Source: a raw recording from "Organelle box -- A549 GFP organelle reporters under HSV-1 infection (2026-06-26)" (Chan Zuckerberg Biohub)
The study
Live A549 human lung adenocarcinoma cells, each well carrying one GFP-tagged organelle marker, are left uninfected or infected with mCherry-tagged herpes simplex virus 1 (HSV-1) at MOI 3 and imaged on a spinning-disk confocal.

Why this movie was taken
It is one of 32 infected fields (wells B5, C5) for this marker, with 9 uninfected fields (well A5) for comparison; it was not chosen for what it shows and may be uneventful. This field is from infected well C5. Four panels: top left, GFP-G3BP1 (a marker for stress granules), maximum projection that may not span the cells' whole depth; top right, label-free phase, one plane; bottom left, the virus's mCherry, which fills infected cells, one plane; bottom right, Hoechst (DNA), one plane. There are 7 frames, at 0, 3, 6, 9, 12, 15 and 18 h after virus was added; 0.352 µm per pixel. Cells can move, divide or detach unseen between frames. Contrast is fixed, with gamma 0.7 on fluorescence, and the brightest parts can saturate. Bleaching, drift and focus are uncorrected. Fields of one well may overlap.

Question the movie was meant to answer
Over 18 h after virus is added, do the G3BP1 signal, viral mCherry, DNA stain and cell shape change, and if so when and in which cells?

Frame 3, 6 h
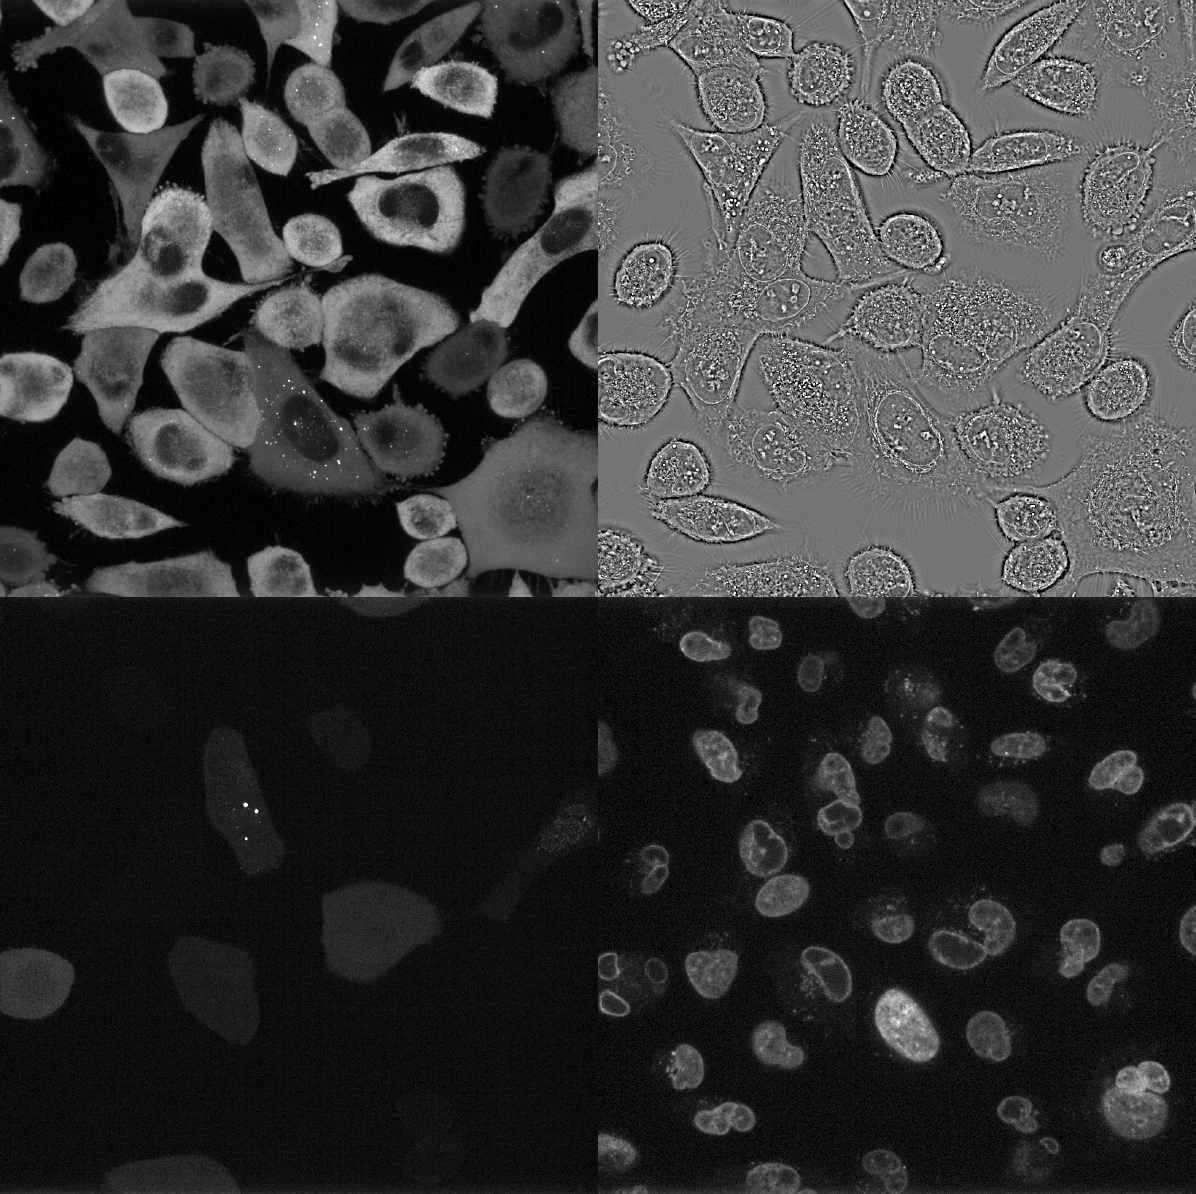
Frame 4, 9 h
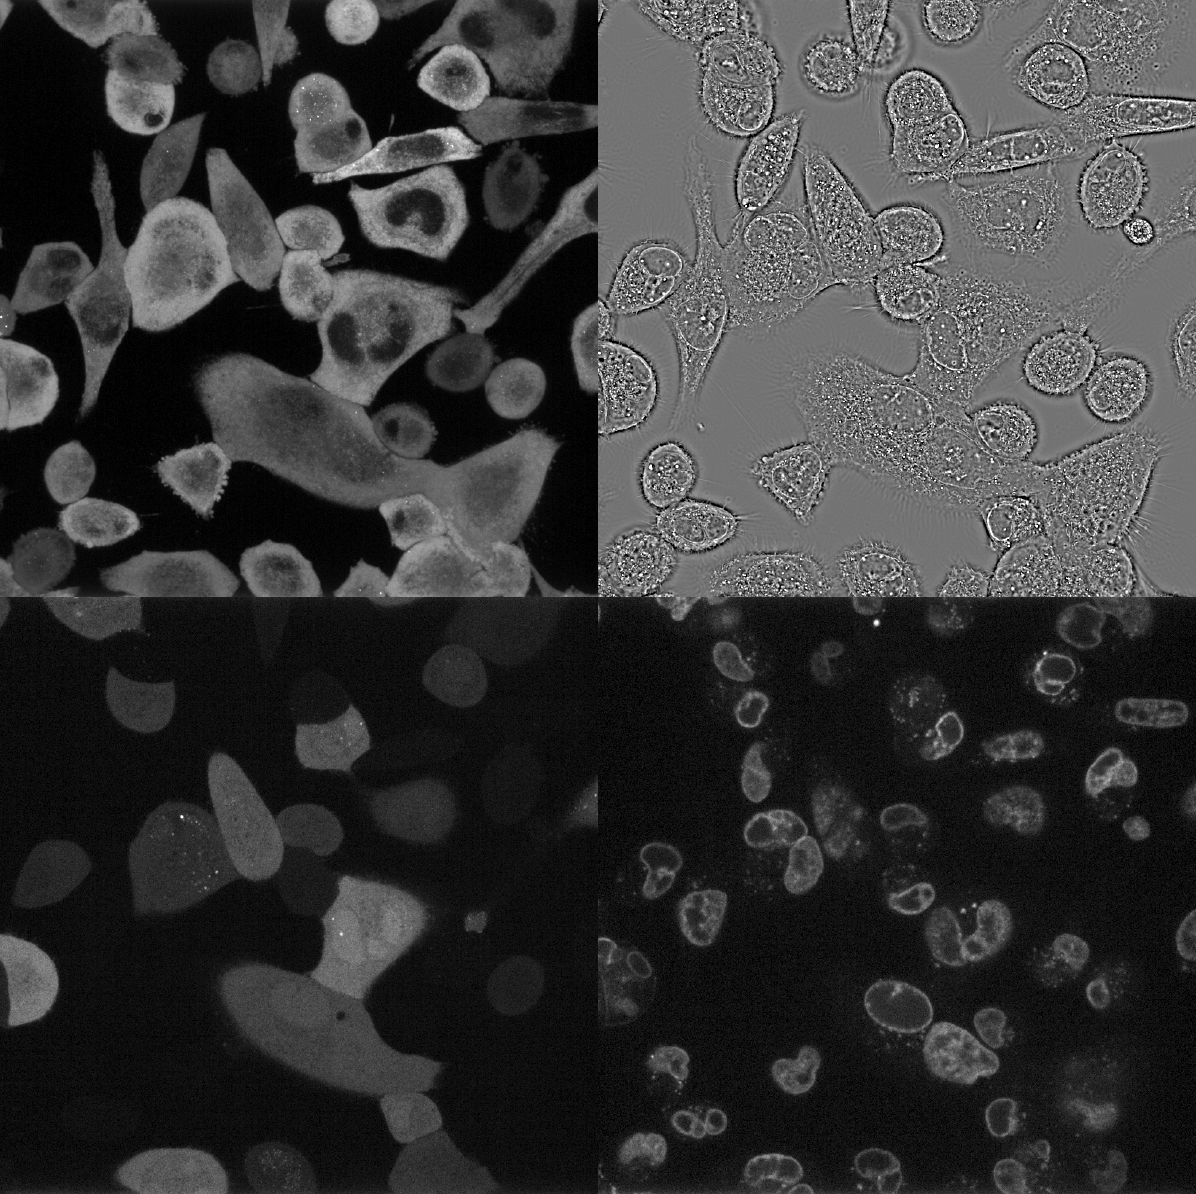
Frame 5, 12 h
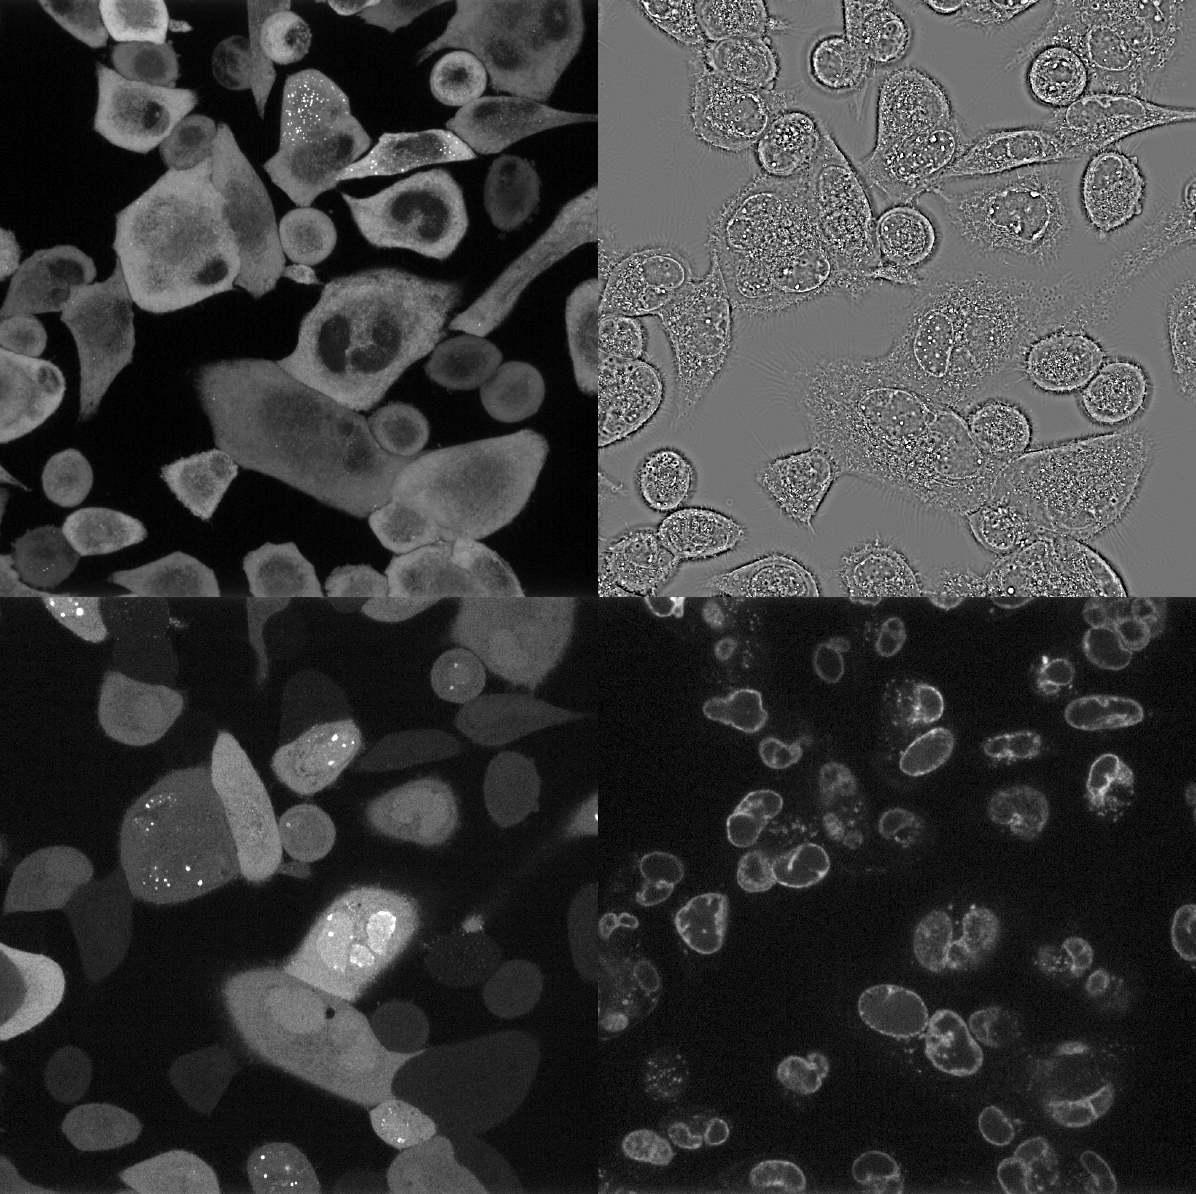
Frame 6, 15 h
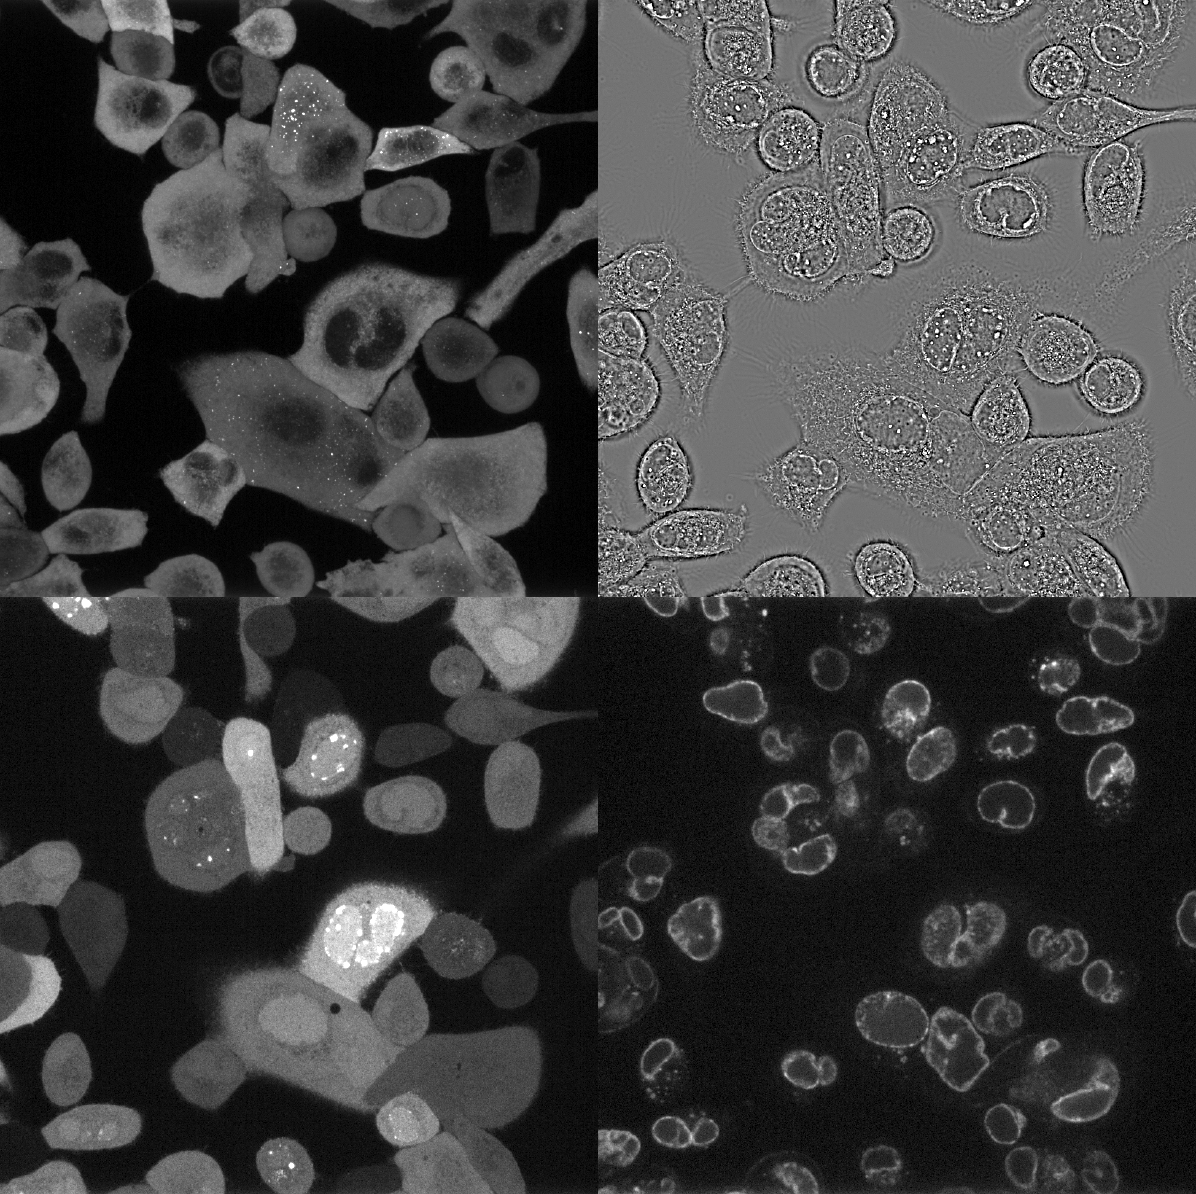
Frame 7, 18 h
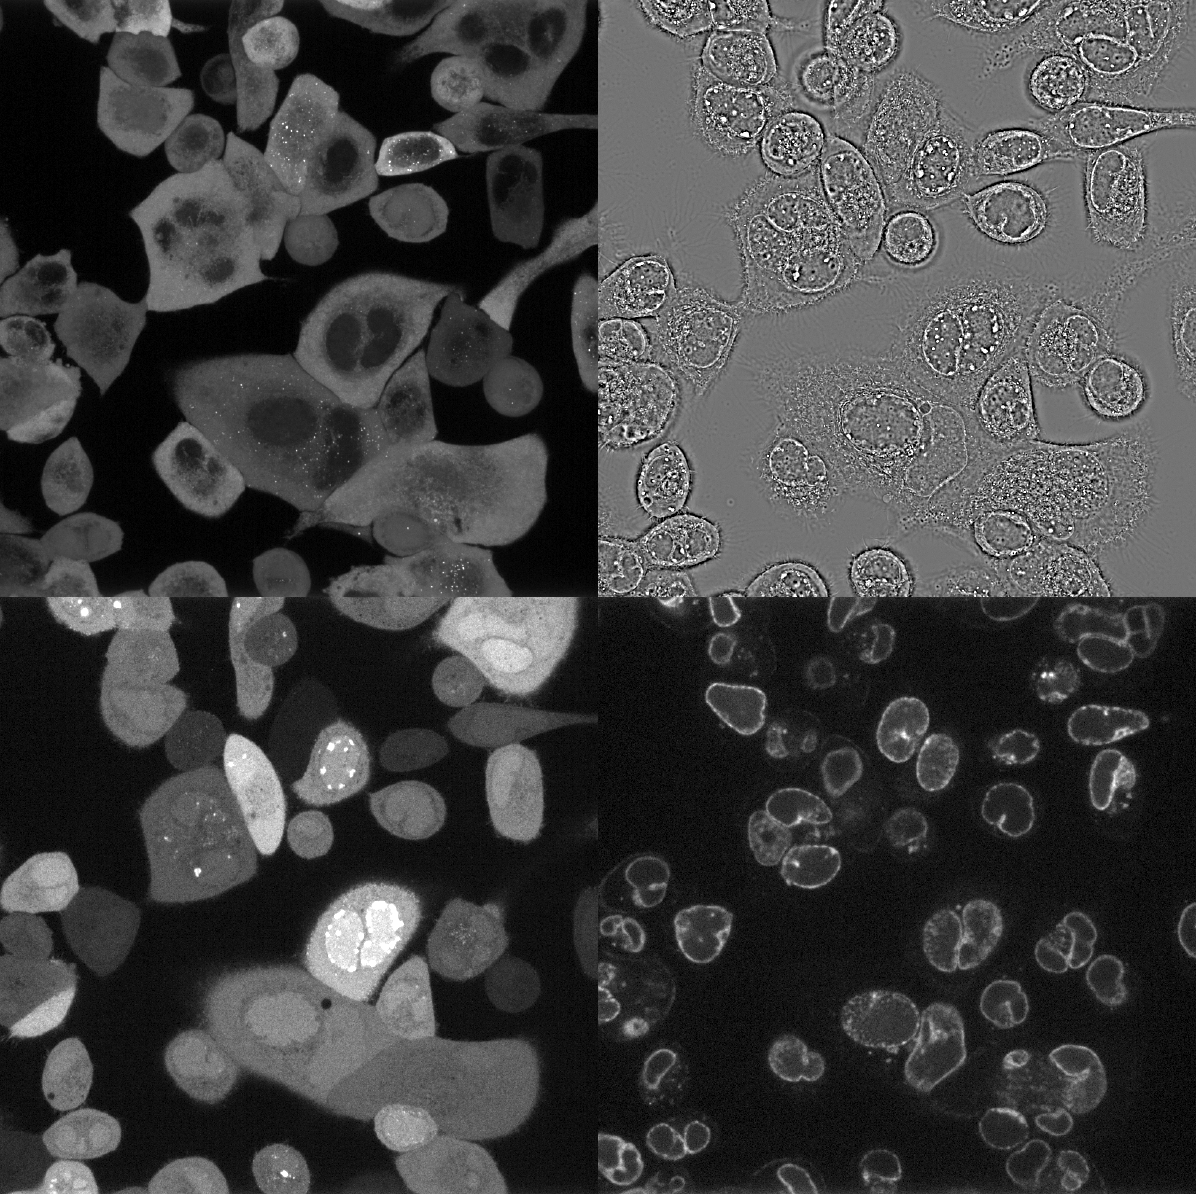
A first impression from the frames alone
G3BP1 puncta appear, vanish after apparent fusion with an HSV-1-expressing cell, then return. Seen: at 6 h the mCherry-negative cell holds dozens of G3BP1 puncta. At 9 h it appears continuous with its mCherry-positive neighbour, evenly mCherry-filled, and G3BP1 is nearly smooth at 9-12 h. Dozens of puncta return at 15-18 h although mCherry stays substantial. Known: HSV-1 encodes factors (ICP34.5, Us11, vhs) that limit PKR signalling and stress granules, and its glycoproteins can drive fusion. Inference: fusion may deliver viral suppressors that dissolve existing granules, with suppression later failing or a different RNA-protein condensate forming. Spontaneous cycling of granules, or dilution on fusion, would look the same at 3 h sampling.

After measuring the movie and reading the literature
Granule spots vanish and return in herpes-infected cells
One cell full of stress-granule-like spots merged with a herpes-infected neighbour, lost nearly all its spots and regained them about 6 hours later, but one cell in another well went through a similar cycle with no merging visible when its spots were lost, so whether merging caused the loss is untested.

First, what could not be tested: the order of fusion and spot loss (both fall in one 3 h gap), whether fusion caused the loss, and whether the spots are true stress granules. One test went against the fusion reading: a cell with no fusion visible at the time also lost and regained spots.

Stress granules are clusters of stalled mRNA and protein formed when translation is blocked; G3BP1 marks them. The observation itself holds, in 1 cell. It has 63 G3BP1 spots at 6 h without mCherry, 5 at 9 and 12 h after joining an mCherry-positive neighbour, then 56 and 60 dimmer spots at 15 and 18 h. Fusion is strongly supported: the areas add up, mCherry is even across the merged cell, and at 9 h two nuclei share it, one hollow as in advanced infection and one still textured, with no border in phase. Sharpness is stable and dilution falls short by about ninefold. The GFP is a maximum projection; thickening alone should not have hidden the 34 brightest spots, but spots beyond its depth cannot be excluded.

Causation is weaker. I tracked 2 unfused cells, chosen by eye. The B5_3 cell had 43, 6, 2, 22 and 29 spots from 6 to 18 h; its loss shows no fusion, though it overlaps a neighbour from 9 h and could have fused later. The C5_9 cell dropped from 26 to 8 and returned only to 12. In 3 of 3 other infected fields, strongly mCherry-positive cytoplasm is nearly spot-free at 12 h and richer at 18 h.

Several measurements go against a neat infection-stage rule. The B5_3 loss mostly preceded clear mCherry. Weakly positive cytoplasm is sometimes rich in spots (up to 18.7 per 10,000 px). Controls at 0-3 h have as many spots as infected fields at 6 h; only the later excess is distinct. In the main field this cell supplies most of the late spots in strongly positive cytoplasm.

I put infection-stage cycling without need for fusion at about 55%, and fusion-delivered suppression at about 25%. The latter survives because the partner nucleus still looked early when its spots had gone.

The nearest paper opened, PMC4810271, reports no granule accumulation with HSV-1 F and KOS and late granules with vhs-defective virus. The genotype here is unstated, and the tagged G3BP1 or live sampling could matter. What remains new is the live loss and return in single cells; I found no report of it in a limited search.

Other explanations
1. Fusion delivers suppressors that dissolve granules (about 25%). For: the granule cell was mCherry-negative at 6 h and at 9 h its nucleus still looked early while the shared cytoplasm was mCherry-filled. Against: 1 case, order unknown, and the B5_3 cell lost spots with no fusion seen.
2. Granule cycling unrelated to infection stage (about 15%). For: the B5_3 loss preceded clear mCherry, and controls had spots at 0-3 h. Against: controls show no late rise.
3. Dilution (about 2%): too small to explain the loss, and G3BP1 level rose; dilution of an upstream stress signal is not excluded.
4. Projection range, focus or overlap (about 3%). Sharpness is steady and overlap is contradicted by the even mCherry and two nuclei, but spots outside the projected depth cannot be excluded.

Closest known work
Nearest opened: PMC4810271 (review, passages read). Same: HSV-1 Us11, vhs, gB and ICP34.5 counter eIF2 kinases at different times; spontaneous granules late with vhs-defective HSV-1. Differs: says granule accumulation is not observed with HSV-1 F and KOS; no live loss-and-return sequence or fusion in the passages read.
PMC6821131 (passages read): vhs-null HSV-1 triggers PKR and granules; no tracking or fusion in the passages read.
Abstract openings only: PMC11998503 (pseudorabies IE180 blocks granules); PMC12011305 (HSV-1 hyperactivates PKR without ADAR1); PMC12817901 (fusion limits the unfolded protein response by Nipah glycoproteins).
PMC4248931 could not be opened.
Left as new: live loss and return of G3BP1 spots in single HSV-1-infected cells (1 fused, 1 clear unfused), and its coincidence with fusion in 1 cell.

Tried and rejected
A 25% threshold over whole fields counted texture and edges, including in controls; 50% with mCherry bins was used instead. Automatic nuclear segmentation merged touching nuclei from 12 h and was dropped. Tracking in B5_6 was abandoned because cells moved too far, so tracked cells are a selected sample. Defocus and simple dilution were tested and do not explain the loss. Not possible here: finer time sampling, membrane marker, z-stacks, second granule marker, mutants.

